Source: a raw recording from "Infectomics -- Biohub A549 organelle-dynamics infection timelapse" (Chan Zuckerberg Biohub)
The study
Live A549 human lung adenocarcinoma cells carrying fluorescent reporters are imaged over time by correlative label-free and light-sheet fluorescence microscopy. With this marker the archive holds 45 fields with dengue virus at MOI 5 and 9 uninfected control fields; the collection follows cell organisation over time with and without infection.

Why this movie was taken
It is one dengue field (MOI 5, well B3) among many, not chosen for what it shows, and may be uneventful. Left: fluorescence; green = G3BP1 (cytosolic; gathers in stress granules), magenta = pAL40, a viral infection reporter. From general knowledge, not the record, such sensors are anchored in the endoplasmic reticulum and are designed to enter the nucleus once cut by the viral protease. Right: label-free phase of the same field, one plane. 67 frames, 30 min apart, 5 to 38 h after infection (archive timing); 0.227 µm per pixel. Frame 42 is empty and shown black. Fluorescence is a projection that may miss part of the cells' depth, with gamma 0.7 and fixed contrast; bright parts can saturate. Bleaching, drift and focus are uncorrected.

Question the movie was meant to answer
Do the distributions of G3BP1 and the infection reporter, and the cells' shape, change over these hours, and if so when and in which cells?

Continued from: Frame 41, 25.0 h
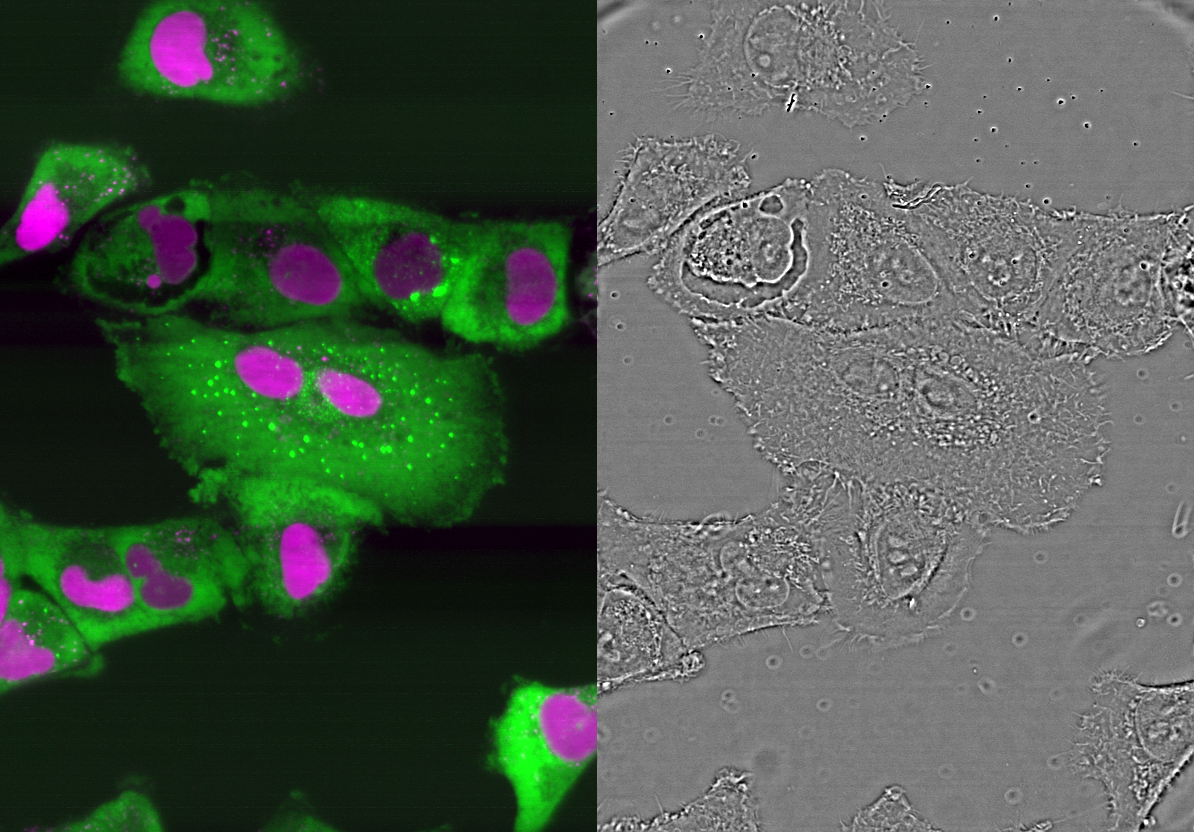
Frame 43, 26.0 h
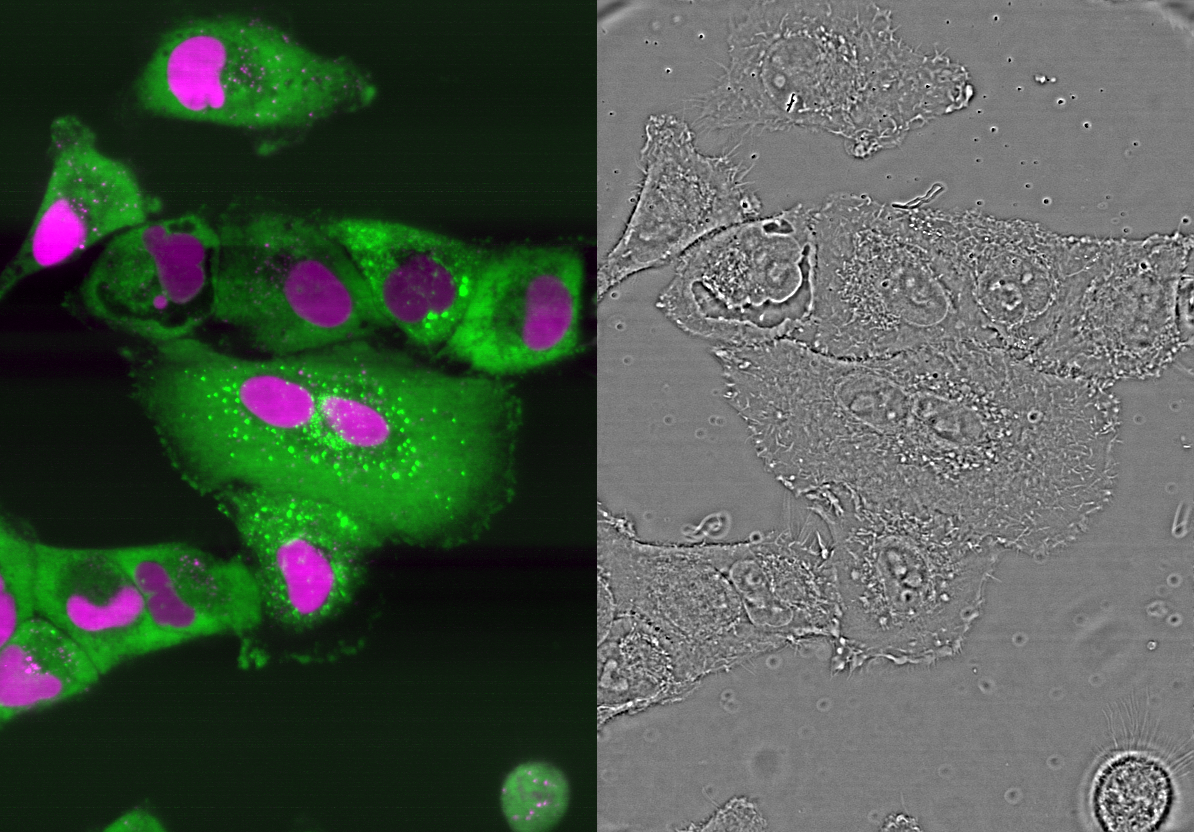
The stress-granule response now reaches the lower daughter: its G3BP1, dispersed at 25.0 h, forms coarse condensates in the lobe touching the binucleate cell and finer ones around its nucleus. This weakens my view that the response does not spread. An intercellular signal is possible, but neighbours reaching their own translation-stall thresholds close together would look the same.

In the binucleate cell, granules draw in around the nuclei and leave the outer lamella nearly clear, as expected from microtubule-based inward transport, though peripheral granules could also dissolve. The third cell of the upper row gains many small granules while keeping its large ones, suggesting a renewed translation block.

The lower-right cell has probably rounded for mitosis: it sits on retraction fibres, with pAL40 mixed through it and no distinct nucleus, as after envelope breakdown; early death is less likely but not excluded. The left-end cell's crescent persists but narrows, so its swelling is not simply progressing to lysis.

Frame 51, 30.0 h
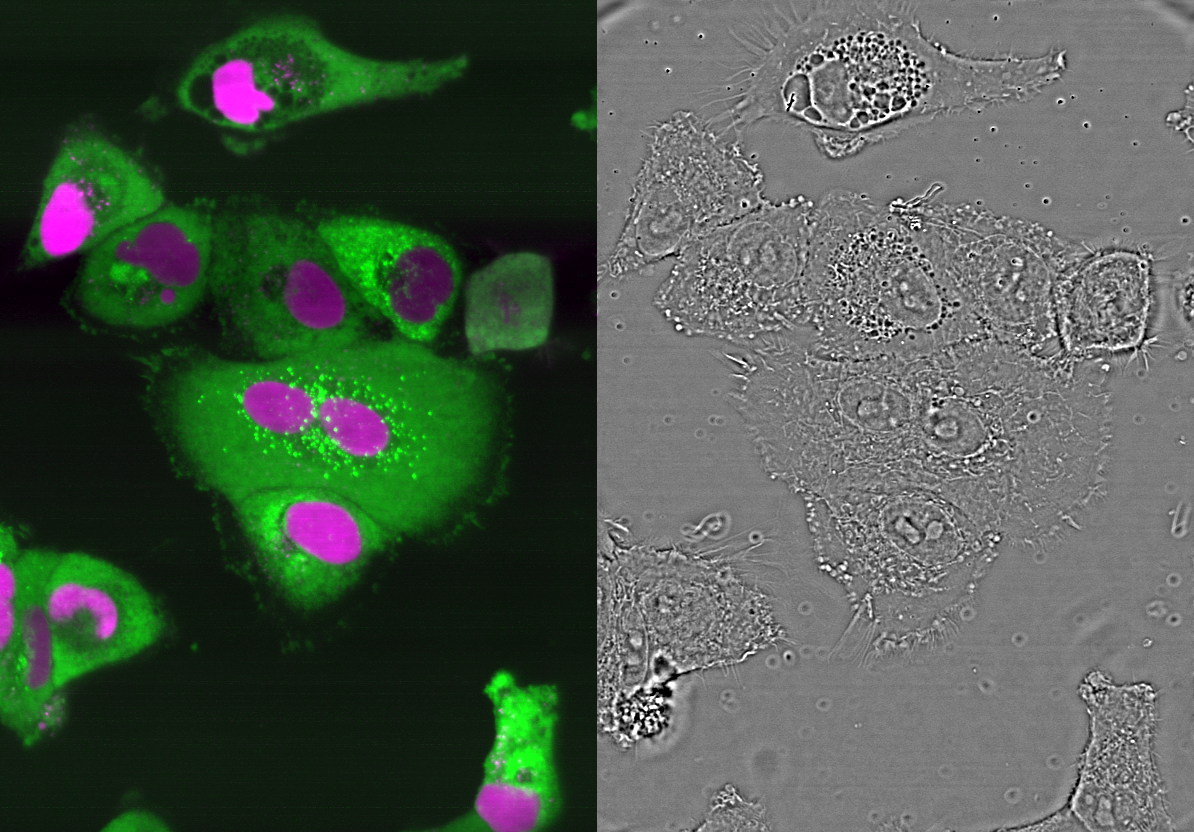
Stress granules prove reversible, and on different schedules in different cells. In the lower daughter they thin out by 28 h and G3BP1 is dispersed again by 28.5 to 29.5 h, with the nucleus still strongly labelled. The daughter that moved to the left cluster forms granules by 27 h and still has them at 30 h, as the binucleate cell does around its nuclei. The left-end cell's crescent has closed by 27 h, making entosis or irreversible injury less likely; fine granules then fill its cytoplasm at 27.5 h, are gone by 28 h, and by 30 h G3BP1 gathers again in the nuclear indentation. Sporadically oscillating granules have been reported in dengue-infected Huh7 cells (PMC5225315), and in hepatitis C PKR and GADD34 oppose each other on eIF2α; something similar could operate here.

The top cell vacuolates from 28.5 h, heavily by 29.5 h, and the second cell of the upper row begins by 30 h, perhaps through swelling of endosomes or ER.

Two fates look worse. The cell in the left cluster that had carried granules since about 19.5 h collapses between 28.5 and 29 h into a dense granular body, probably dead. The right-end cell contracts within half an hour, its nuclear pAL40 mixing into the cytoplasm: mitotic entry or membrane failure. The lower-right cell has respread with a reformed nucleus by 27.5 h, which supports mitosis there, if it is the same lineage.

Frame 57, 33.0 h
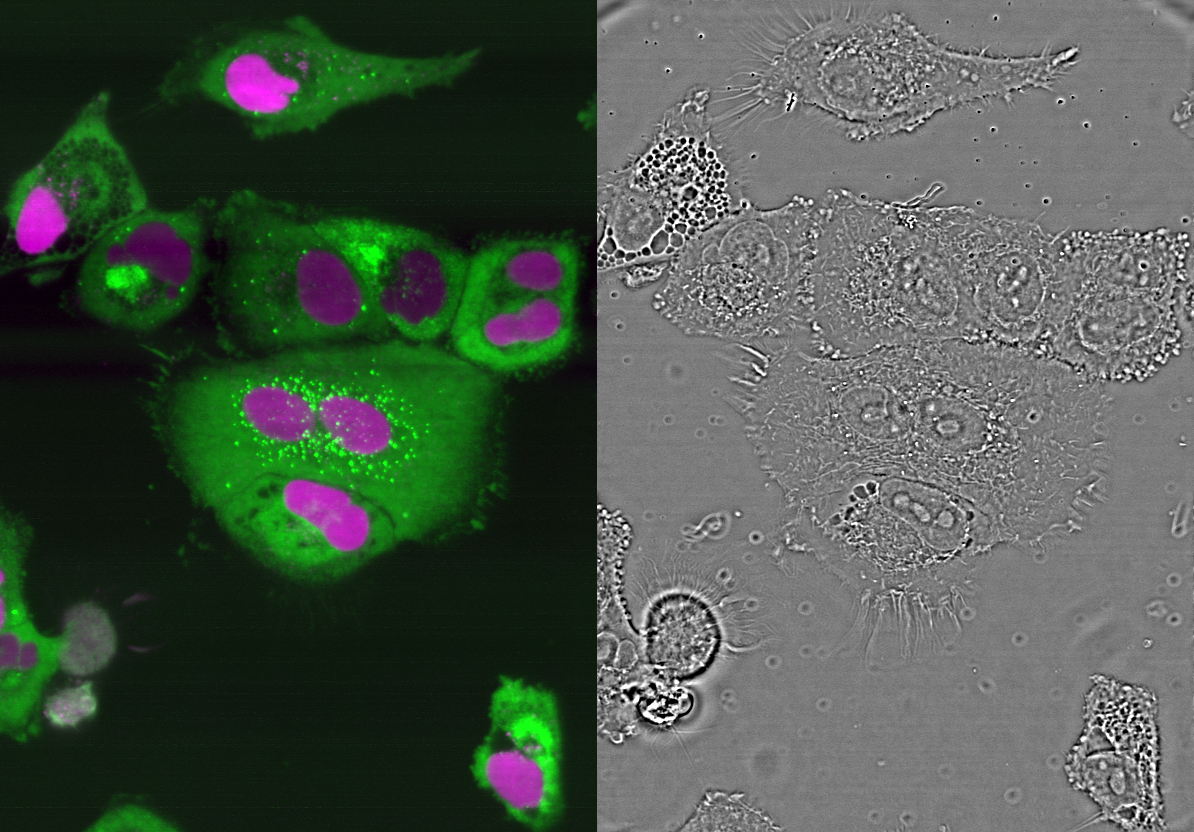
The right-end cell was in mitosis: it splits through 30.5 h into two daughters by 31 h, and both regain nuclear pAL40 and cytoplasmic G3BP1. This rules out the membrane failure I considered at 30 h. The daughters then close up, and by 33 h two nuclei lie within one continuous G3BP1-filled outline with no visible boundary, so cytokinesis has probably failed and left a binucleate cell. A dividing cell in an uninfected control field rejoined in the same way, so infection need not be the cause. In the left cluster, the cell with the curved nucleus loses its nuclear boundary at 32.5 h and rounds on retraction fibres by 33 h, its pAL40 mixed and dim. It could be dividing too, but death is not excluded.

Vacuolation recurs as a transient episode in separate cells. The top cell has largely cleared by 31.5 to 32 h and the second cell of the upper row, most swollen at 31 h, by 32.5 h, while the upper-left and lower-right cells swell from about 31.5 h and the lower daughter by 33 h. Reversible endosome or ER swelling fits better than terminal injury.

Sparse G3BP1 granules appear in both cleared cells by 33 h, perhaps a translation stall following membrane stress, though two cells could be coincidence. The binucleate cell's granules persist, and the left-end cell's perinuclear G3BP1 patch becomes compact and bright.

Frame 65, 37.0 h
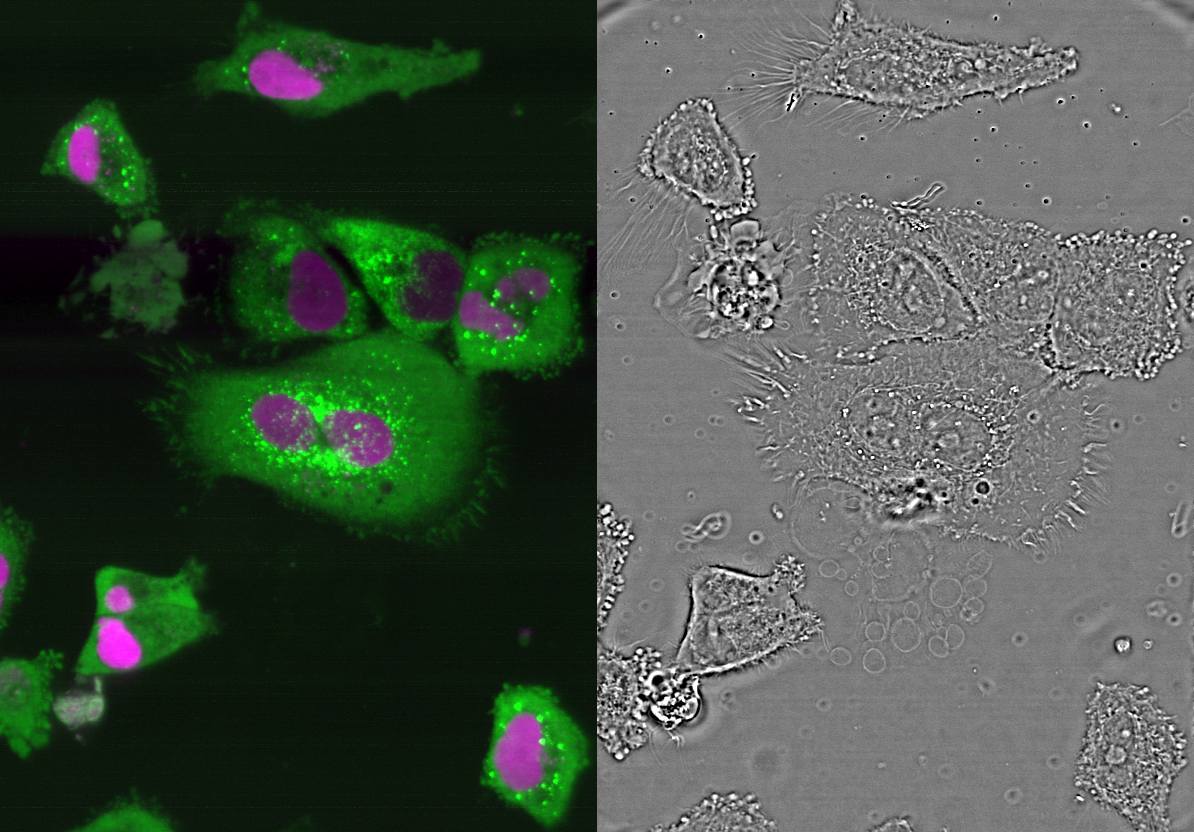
Two infected cells now die, apparently by losing membrane integrity. The lower daughter's vacuoles enlarge through 34 h; by 34.5 h it has collapsed, its pAL40 spilling from the nucleus and G3BP1 fading. It balloons, then loses nearly all its signal by 36.5 to 37 h, leaving empty membrane bubbles on the substrate. The left-end cell, its dense perinuclear G3BP1 patch intact at 35.5 h, is a blebbed, collapsed remnant by 36.0 h and pale by 37 h. This looks lytic, as in necrosis, pyroptosis or late apoptosis, but no death marker separates these. My view of vacuolation as reversible needs qualifying: the lower daughter's episode ended in death.

The upper-left and lower-right cells instead clear their vacuoles by about 34.5 to 35 h and then form G3BP1 granules, strengthening the link between vacuole recovery and stalled translation. The right-end binucleate cell left by the 31 h division also forms granules, from 33.5 to 34 h, without obvious vacuoles, so swelling is not required. The central binucleate cell survives, its granules denser around the nuclei.

The rounded left-cluster cell was dividing: two daughters appear at 33.5 h, then respread together with unequal nuclei, which could reflect faulty chromosome segregation.

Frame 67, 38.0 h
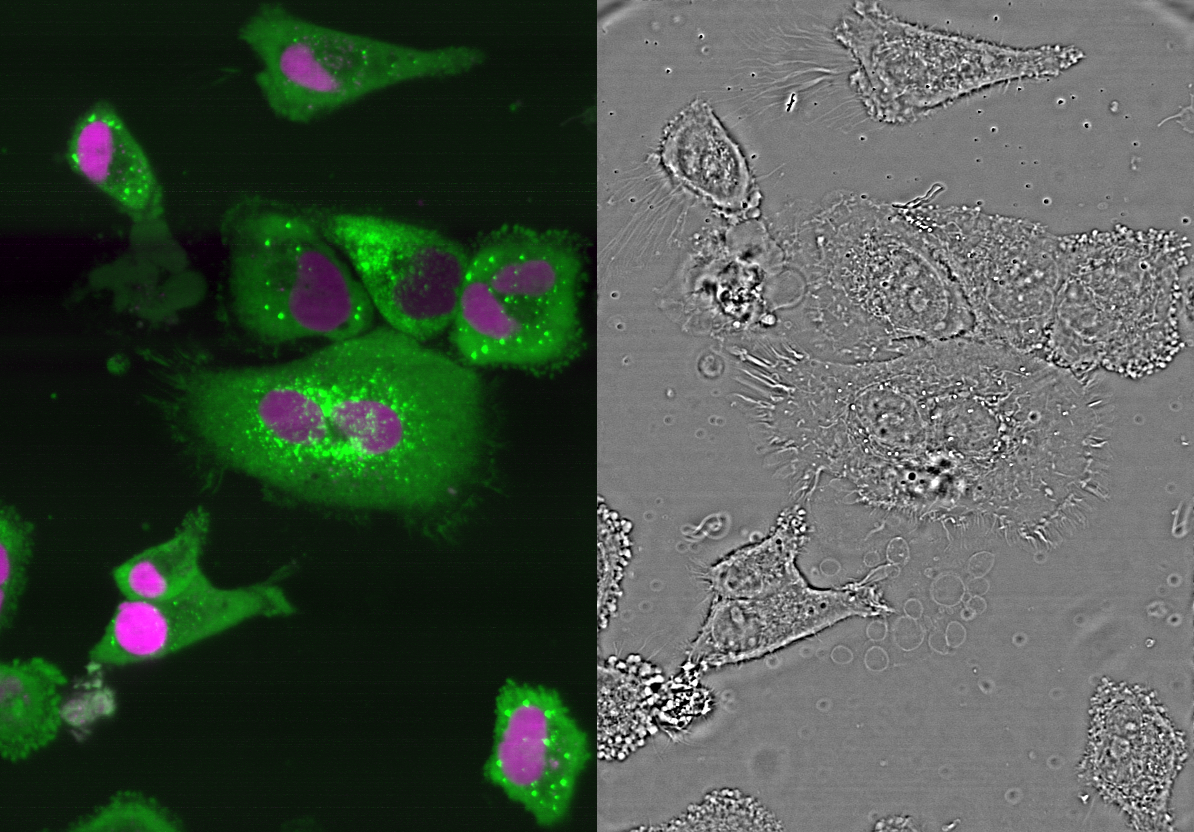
The surviving infected cells stay motile and keep their stress response to the end of the movie. The binucleate cell again throws out a ruffle over the dead lower daughter's membrane bubbles at 37.5 h and withdraws it by 38 h. Phase-dense material at that edge ends nearer the nuclei and some bubbles vanish, so the cell may be engulfing debris, though displacement is possible. Its perinuclear G3BP1 granules persist, but its nuclear pAL40 has fallen to less than half its 26 h level, and upper-row nuclei have lost a third or more. Reporter turnover without fresh synthesis would do this if translation is blocked; bleaching may contribute, though reporter in one control field held steady over these hours.

In the second cell of the upper row, granules resolve into a few large, separate foci, as fusion with partial dissolution would produce. The larger left-cluster daughter gains fine G3BP1 specks by 38 h, perhaps an early translation block, while both daughters send out processes. The upper-left cell has contracted but keeps its granules. The left-end remnant fades further, consistent with continued leakage after lysis.

Across the movie, nuclear pAL40 rises well before G3BP1 condenses, but the cells' later fates diverge: granules, division, vacuolation or death. Three uninfected control fields, all from one well, show no comparable nuclear entry, and no granules or vacuolation were seen in the frames examined, so these changes go with infection; division and lobed or paired nuclei occur in both.

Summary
Dengue translates and copies its RNA at the ER; pAL40 should report the viral protease by entering nuclei, while G3BP1 condenses when translation initiation stalls. Here pAL40 began as cytoplasmic puncta (5 h), entered some nuclei from about 9 h and labelled nearly every nucleus by 16 h, while G3BP1 remained dispersed. Granules appeared in the third cell of the upper row by 17 h, but only at 24.5 h in the binucleate cell and by 26 h in the lower daughter, which dispersed them again by 28.5 to 29.5 h; in the left-end cell one burst lasted under an hour (27.5 h). The binucleate cell kept its granules, drawn in around the nuclei, until 38 h. From 24.5 h several cells vacuolated; most cleared, then some formed granules. Labelled cells still divided, at about 13.5, 31 and 33.5 h, though the 31 h daughters rejoined as one binucleate cell. A granule-bearing cell of the left cluster collapsed by 29 h, and the lower daughter and left-end cell died between 34.5 and 37 h, apparently by lysis. A common reporter response thus preceded divergent fates, probably set by each cell's own stress thresholds.

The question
Largely answered. Both distributions change clearly: pAL40 moves from puncta (5 h) to nearly all nuclei (16 h), and G3BP1 condenses later in a subset of cells (binucleate cell dispersed at 24.0 h, granular at 24.5 h; several cells by 38 h). Shape also changes through ruffling and mitotic rounding, then vacuolation (24.5 to 34 h) and lysis (29 to 37 h). No uninfected cells are in view, but in control fields of the same experiment nuclear pAL40 stays about level with the surrounding cytoplasm to 38 h, against around ten times it here by 27 to 33 h, and no granules or vacuolation were seen in the frames examined. Leakage, imaging stress or crowding alone are therefore unlikely causes. The controls come from a single well, and what links infection to granules, vacuoles and death is not reported. Fading of the puncta is no guide, as it happens in controls too. Projection, uneven illumination and saturation limit comparisons of intensity, and cells entering or leaving the field limit lineage tracking.

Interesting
First, granule timing differs widely between touching cells and does not simply follow nuclear pAL40: the early-granule upper cell has one of the dimmer nuclei at 24.5 h. Viral RNA load or PKR sensing could set the threshold, although dengue suppressed stress granules and eIF2α phosphorylation in Huh7 cells (PMC5225315), so granules in so many cells here are notable. The asynchrony is secure, the cause a guess; single-cell viral RNA FISH with phospho-eIF2α staining, and PKR knockout, would test it.

Second, vacuolation is often reversible and at least five cells (left-end, top, second of the upper row, upper-left, lower-right) form granules within about an hour of clearing, suggesting membrane stress followed by a translation stall. Recovery is clear, the link moderate, because the right-end cell forms granules without obvious swelling. Endosome and ER markers and dextran uptake would help.

Third, labelled cells divide, and the left-cluster daughters have unequal nuclei at 38 h while the right-end daughters rejoin. Infection may disturb division, but lobed and paired nuclei are common in uninfected fields, where a dividing cell also became binucleate, so confidence is low. Histone-labelled cells, infected and uninfected, would give error rates.

